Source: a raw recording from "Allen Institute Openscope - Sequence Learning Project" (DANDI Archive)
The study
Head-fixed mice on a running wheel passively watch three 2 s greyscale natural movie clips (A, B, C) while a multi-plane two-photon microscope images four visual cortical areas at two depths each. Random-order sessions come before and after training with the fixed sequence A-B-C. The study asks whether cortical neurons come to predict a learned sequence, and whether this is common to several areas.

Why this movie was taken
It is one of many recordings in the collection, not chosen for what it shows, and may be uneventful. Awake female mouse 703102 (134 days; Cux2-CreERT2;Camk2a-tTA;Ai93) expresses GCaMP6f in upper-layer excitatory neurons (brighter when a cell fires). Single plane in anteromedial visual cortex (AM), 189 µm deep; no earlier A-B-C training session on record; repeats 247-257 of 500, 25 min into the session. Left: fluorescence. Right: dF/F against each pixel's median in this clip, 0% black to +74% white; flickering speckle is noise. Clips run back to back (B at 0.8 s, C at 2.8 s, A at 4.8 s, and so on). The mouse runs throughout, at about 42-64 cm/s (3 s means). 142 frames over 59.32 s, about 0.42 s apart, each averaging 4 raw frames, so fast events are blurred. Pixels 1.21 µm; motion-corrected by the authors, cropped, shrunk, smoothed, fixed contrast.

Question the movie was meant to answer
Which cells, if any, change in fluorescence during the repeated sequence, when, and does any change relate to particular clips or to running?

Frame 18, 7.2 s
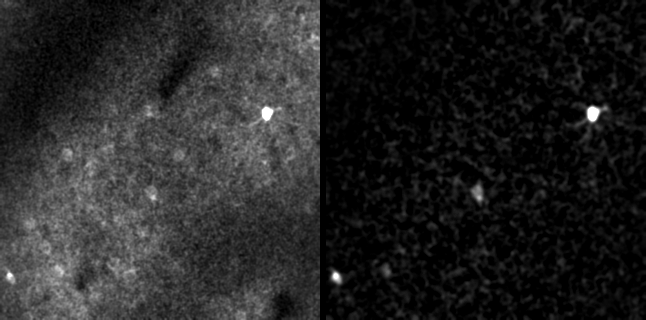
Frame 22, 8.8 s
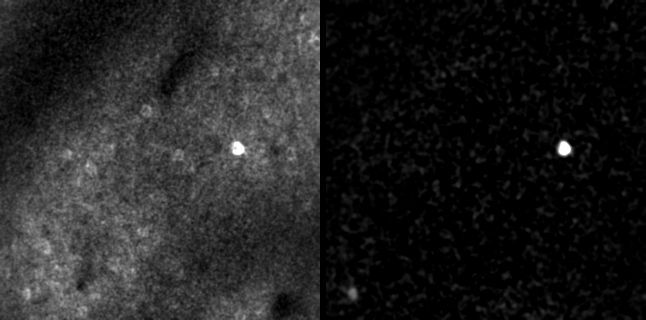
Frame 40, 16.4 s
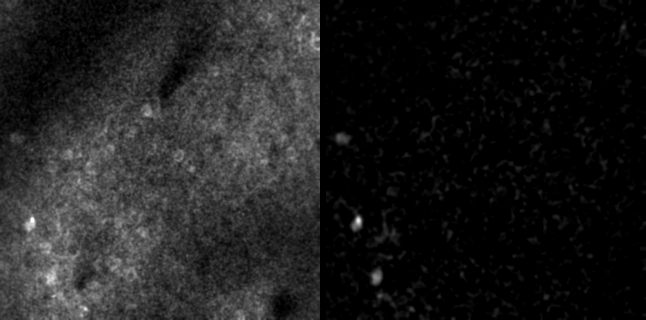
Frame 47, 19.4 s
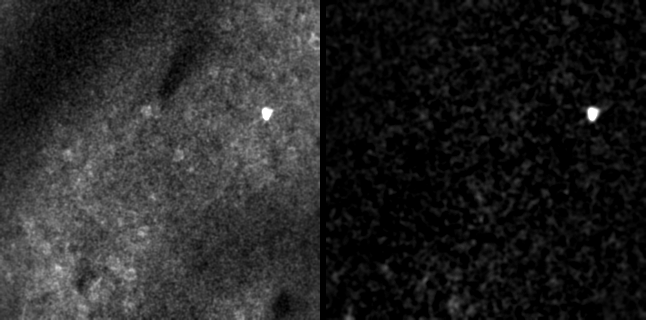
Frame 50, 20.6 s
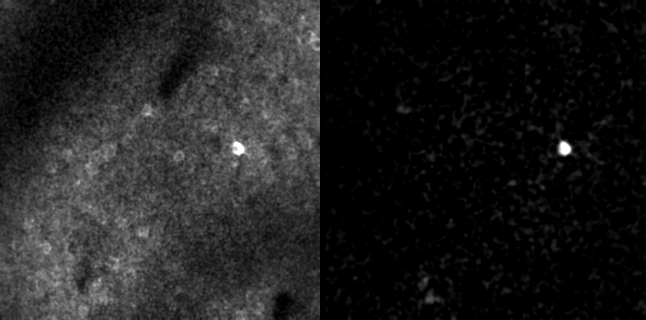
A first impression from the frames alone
The intermittent 'early-B' central neuron also fires just after C begins, so it may signal clip changes rather than B. Seen: the same site is clearly active shortly after B's onset at 7.2, 25.2 and 43.3 s. It is active again at 45.4 s and 57.2 s, each shortly after C's onset, and in the 43-46 s cycle it cleared at 44.2 s between the two events. Much weaker smudges lie at this site at 1.3, 16.8 (A's onset) and 55.5 s. The notes listed it as joining B only. Inference: it may respond to scene cuts or luminance steps, or to transitions when the network is excitable, unlike the five position-specific neurons. Averaging blurs latency and identity rests on position.

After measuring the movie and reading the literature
One neuron fires after several clip changes
One mouse visual-area neuron fired strongly five times in a minute of film, three times just after clip B began and twice just after clip C began, and a probably matching cell later also fired after two of four switches to a grey screen, but never strongly after clip A began.

The first reader noticed that a neuron listed as joining clip B also fires just after C begins. This is confirmed: five strong events, at 3 of 10 B onsets and 2 of 10 C onsets, 0.32-0.54 s after onset. Their images match (correlations 0.84-0.92, quiet-frame 95th percentile 0.19), so separate B and C cells are unlikely. Frame shifts are at most 0.3 px. Averaging four raw frames blurs latency but cannot make a local cell appear at onsets.

The proposal that it signals clip changes fares less well, and the negative counts come first. Strong responses at A onset number 0 of 25 over three sessions; A gave only weak events, 3 of 10 in the first. On day 148 it responded to 3 of 24 changes and 0 of 5 same-clip repeats, too few to tell change from no change. Gating by network excitability is not supported (pre-onset neuropil, p 0.46). Clip luminance, clip images and the other repeats were not available.

What does favour a broader trigger comes from later sessions of the same mouse. At the registered site, day 142 shows 3 of 3 peaks early after an onset (two B, one C) and day 148, in random order, 3 of 4: two of four switches to grey and one B-to-C. Six of seven held-out peaks are early (p 0.02), though neither session is significant alone (p 0.054, 0.21). Grey exceeds other day-148 onsets (2 of 4 vs 1 of 25, p 0.042, post hoc). Both grey responses follow C, so an offset response is equally open, and one begins in a frame stamped 0.07 s early, as in other fast cells. The mouse ran in the first movie and was still in the later ones, so running is not required.

Identity across days is inferred. Footprint shape ranks 1 of 38 sites on day 148 but only 6 of 38 on day 142, and just 1-2 of 12 nearby sites recur. Other sites early after several clips exist in this mouse and another, so the cell is uncommon rather than unique.

Seen: events of one structure after B and C onsets. Inferred: the same cell after grey. Untested: the cause. The nearest opened paper, PMC10619982, reports higher pooled visual firing where successive movie frames differ; sparse variable episodes are known in V1 (PMC8397750), and training moves V1 activity toward grating transitions (PMC10849505). No dataset paper was found. What remains is a single-cell case of a known kind.

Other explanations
1) Content-tuned neuron with two movie episodes (a feature shared by early B and early C) and variable gain, about 30%. For: strong A responses 0 of 25; variable episodes are usual (PMC8397750). Against: grey-onset responses, if same cell; weak A events 3 of 10 in main.
2) OFF/offset or local darkening cell, about 10%. For: both grey responses follow C. Against: B follows A in the fixed sequence, so more than one offset is needed; luminance unknown.
3) Different cells at the site across sessions, B/C onset cell on day 134 and an offset cell on day 148, about 8%. For: few neighbours recur, day-142 shape rank only 6 of 38. Against: day-148 shape rank 1 of 38.
4) Chance timing of spontaneous events, about 5%.
5) Two overlapping cells, one B and one C, about 1%: contradicted by a check.
6) Motion, neuropil, running or display artefact, about 1%: shifts at most 0.3 px, annulus subtracted, mouse running in main but still in later movies.
Raw-data handling: averaging four raw frames (0.42 s) blurs latency and could turn a short event into one frame, but cannot place a local cell image at onsets; per-clip median baseline and display scaling are the same for all onsets. Excerpting matters most: about 10 of 500 repeats, so response rates and the A-onset lack are imprecise.

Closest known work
Nearest: PMC10619982 (passages opened): ensemble firing in visual regions, with AM-PM among the areas, is negatively correlated with frame-to-frame image similarity, i.e. more at abrupt change. Same: movies, AM, change. Differs: pooled spiking in one movie. Left as new: one imaged cell with events after B, C and probably grey onset.
PMC8397750 (passages opened): V1 L2/3 sparse movie episodes with variable gain over weeks. Differs: V1, moments of a movie, no clip-change cells in passages read.
PMC10849505 (passages opened): after grating-sequence training more V1 L2/3 cells peak at or near element transitions. Differs: V1, gratings, population.
PMC11933010 (passages opened): collicular natural-movie clusters; nothing on clip changes in passages read.
PMC11787536 and PMC10203305 (search openings only): stimulus-non-specific signals to unexpected events; human film-cut responses.

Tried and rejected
Claim of a response whichever clip begins: narrowed, A strong 0 of 25. Excitability gating: p 0.46. Two-cell account: not supported. Motion: none. Circular-shift test (p 0.09, 0.10, 0.21) is uninformative because 2 s shifts reproduce the alignment. Uniqueness: other sites were flagged as early after more than one clip: 2 of 44 on day 142 and 1 of 43 on day 148 besides this one, 3 of 64 in the day-131 PM movie, 0 of 35 in the other PM movie, so the kind is uncommon, not unique. Another mouse (15 sites): one grey-onset site, 3 of 8 greys, 1 of 7 A, 1 of 6 C. Day 148 frame 95 rejected: a neighbour. Literature searches on offset and cut cells found no match.

